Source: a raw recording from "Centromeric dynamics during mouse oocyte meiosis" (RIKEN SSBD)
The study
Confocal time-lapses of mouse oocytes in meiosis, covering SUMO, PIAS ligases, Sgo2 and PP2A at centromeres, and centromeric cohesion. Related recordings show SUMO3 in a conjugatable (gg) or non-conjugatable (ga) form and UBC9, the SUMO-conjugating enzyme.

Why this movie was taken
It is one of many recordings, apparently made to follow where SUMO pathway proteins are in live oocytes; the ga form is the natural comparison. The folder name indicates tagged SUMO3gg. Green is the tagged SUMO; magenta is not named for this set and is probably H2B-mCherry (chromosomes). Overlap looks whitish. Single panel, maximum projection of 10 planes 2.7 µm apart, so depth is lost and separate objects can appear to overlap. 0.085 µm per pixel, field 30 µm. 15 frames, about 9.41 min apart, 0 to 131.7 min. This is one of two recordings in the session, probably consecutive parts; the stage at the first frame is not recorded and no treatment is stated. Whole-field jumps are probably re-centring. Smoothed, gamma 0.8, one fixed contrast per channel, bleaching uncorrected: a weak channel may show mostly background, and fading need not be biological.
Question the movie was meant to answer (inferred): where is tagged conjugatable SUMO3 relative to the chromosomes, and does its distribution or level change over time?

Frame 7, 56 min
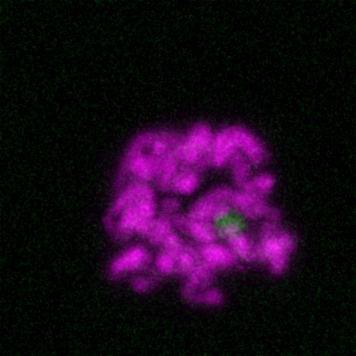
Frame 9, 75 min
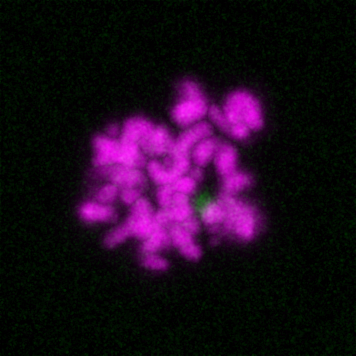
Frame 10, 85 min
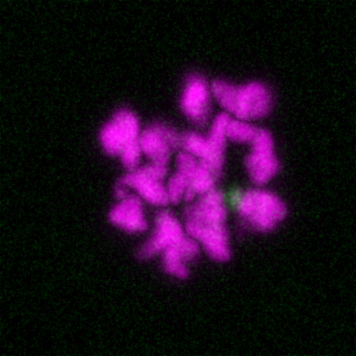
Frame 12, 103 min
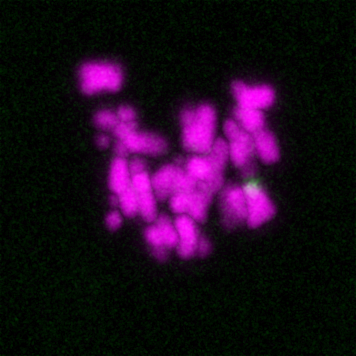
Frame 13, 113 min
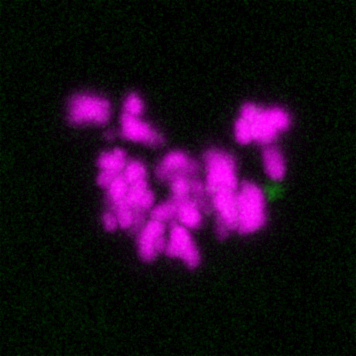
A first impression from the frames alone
A single SUMO3 body survives through prometaphase I and keeps company with one bivalent. Frames: a patch broad at 47 min narrows steadily, is compact and brightest at 103 min, then fades. Only one distinct focus is visible from 56 min. From 113 to 132 min it stays at or over the same rod while the other neighbour separates. Inference: it could mark one particular bivalent, for example one bearing a nucleolar organizer or a large heterochromatin block, or be a sticky remnant or tag aggregate. The summary reports a lasting focus in a second gg oocyte and none in one ga oocyte by about 85 to 94 min, which hints that conjugation is needed, on thin evidence.

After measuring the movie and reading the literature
A shrinking SUMO spot, probably a nucleolus remnant
When the nucleus of a mouse egg cell breaks open, what is probably the last piece of its large nucleolus lingers among the chromosomes as one small spot of tagged SUMO; it was still visible about 85-94 minutes later in both of the cells with attachable SUMO that could be followed, and had faded by 25-40 minutes in the two cells without it.

Tests that the claim needs and that could not be run come first: a nucleolar marker, a DNA probe, fine z-stacks and many matched cells. What follows is seen in four oocytes with nuclear breakdown in view, two with conjugatable and two with non-conjugatable SUMO3; identity and cause are inferred.

The first four frames show the germinal vesicle, 25.5 µm across, with a ring-bounded sphere inside that fits the nucleolus. By 38 min the nucleoplasm has lost its green but the sphere is still filled. A 2.4 µm patch follows and shrinks to 1.2 µm by 132 min, above every random chromosome point in 9 of 9 frames from 56 min. The body is real. Its company with one bivalent is not established: it lies beside another mass until 104 min, off the chromosome mask at 113 and 122 min, and over mid-rod at 132 min.

A dissolving nucleolus is the best fit, about 70%. The other conjugatable oocyte, L16, goes from a 10.8 µm sphere through a 5 µm patch to a small dot, and a non-conjugatable one, L6, has two spheres and then two patches. Against it, the signal sits in a chromatin gap in only 2 of 4 oocytes; in L16 and L6 it overlies bright H2B, as a heterochromatin block would. The step from sphere to patch is not resolved in the main movie or in L9.

Conjugation is not needed for a patch: 2 of 2 non-conjugatable oocytes form one. The body is still visible 85-94 min after breakdown in 2 of 2 conjugatable oocytes and has faded by 25-40 min in 2 of 2 others. Four cells cannot establish this (Fisher one-sided p = 1/6), and time zero, expression and frame interval were not matched. Chromosomal green also falls faster in the non-conjugatable cells, so relative to chromosomes the L9 body is no weaker than the conjugatable ones. The difference may be general SUMO retention. A later conjugatable recording shows no body.

Projection cannot have made the body, which is compact and followed over ten frames, but it can make it appear to touch or leave a chromosome. Planes 2.7 µm apart can miss part of a 1.2-1.8 µm body, so frame-to-frame brightness, including the 104 min peak, and size are approximate.

The nearest paper opened, PMC11503394, says the structure disintegrates gradually and stays recognisable for some time in the mouse. SUMO in the putative remnant, and its longer visibility when conjugatable, were not found in print, but the source paper could not be found.

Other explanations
1. Left-over heterochromatin block (chromocentre), about 15%. For: H2B overlap in L16 and ga L6; the second spot at 38-47 min is of this kind. Against: the main body is in an H2B gap at 56-94 min and nearly H2B-free at 113-122 min (0.08-0.15).
2. Tag aggregate or the bright dot over the nucleolus at 19-28 min, about 8%. For: that dot is compact and saturated; similar dots occur in L16 before breakdown. Against: no compact dot is seen in the sphere at 38 min; the body starts at 2.4 µm (L16: about 5 µm) and shrinks.
3. Marks one particular bivalent, about 10% (a separate question from what the body is). For: near one rod for 3 frames; L16's dot stays in one chromosome group. Against: position on the rod changes and it leaves the mask for 2 of those 3 frames. A remnant on an rDNA-bearing chromosome is untested.
4. Imaging: bleed-through is excluded for the body at 113-122 min. Bleaching may add to the late fade and to loss in ga; L9 had about 90 earlier frames at 6.6 min intervals, though its GV was still bright (0.53) at frame 86.
5. Conjugation is needed for the body to form: contradicted, 2 of 2 ga oocytes show patches.

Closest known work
Nearest: PMC11503394 (opened in passages), review of the mouse oocyte nucleolus/karyosphere. Same: it disintegrates gradually at nuclear breakdown and 'remains structurally recognizable for some time in the mouse'. Differs: no SUMO in the passages returned and no live timing of a late dot. What is left as new is only SUMO3 in the putative remnant and its longer visibility in gg than ga. PMC8082495 (opened in passages): live fibrillarin-GFP in the GV nucleolus; no post-breakdown remnant in the passages. PMC4616058 (opened in passages): SENP3 lies outside the nucleolus in GV oocytes, then at chromosome region and spindle; its knockdown lowers SUMO-2/3 conjugates; no remnant in the passages. PMC10416848 (opened in passages): human GV chromatin; nothing on a remnant. PMC5459497 (abstract only): SUMO-1 but not a conjugation-defective mutant enters intranucleolar bodies after DNA damage; other cells and stage. PMC11496499 (abstract only): SUMOylated Aurora-B in mouse oocytes.

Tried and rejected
Automatic brightest-spot tracking picked the second spot at 38-47 min and other peaks in L16 frames 6-8; seeds were set by hand there. In L16 the patch at frames 7-8 is likewise below the random-point maximum (0.239 against 0.421; 0.188 against 0.267), because other bright green patches are present; in ga L6 frame 6 also (0.144 against 0.203). ga L6 frames 11-13 and L9 frames 97-98 peaks are at noise; L9 frame 96 equals the random maximum (0.048 against 0.047). Time zero is uneven: the gg cells still have a full sphere at zero, both ga cells already have a patch, so ga times may lag by one or two frames; adding 20 min to L9 still gives 0.10 at 46 min. Contrast is set per movie, so only ratios within a cell were compared. Bright off-chromosome dots in gg 1_L14 frames 3, 6, 7 come and go. UBC9 movies could not be added (five-movie limit). Ten searches used.

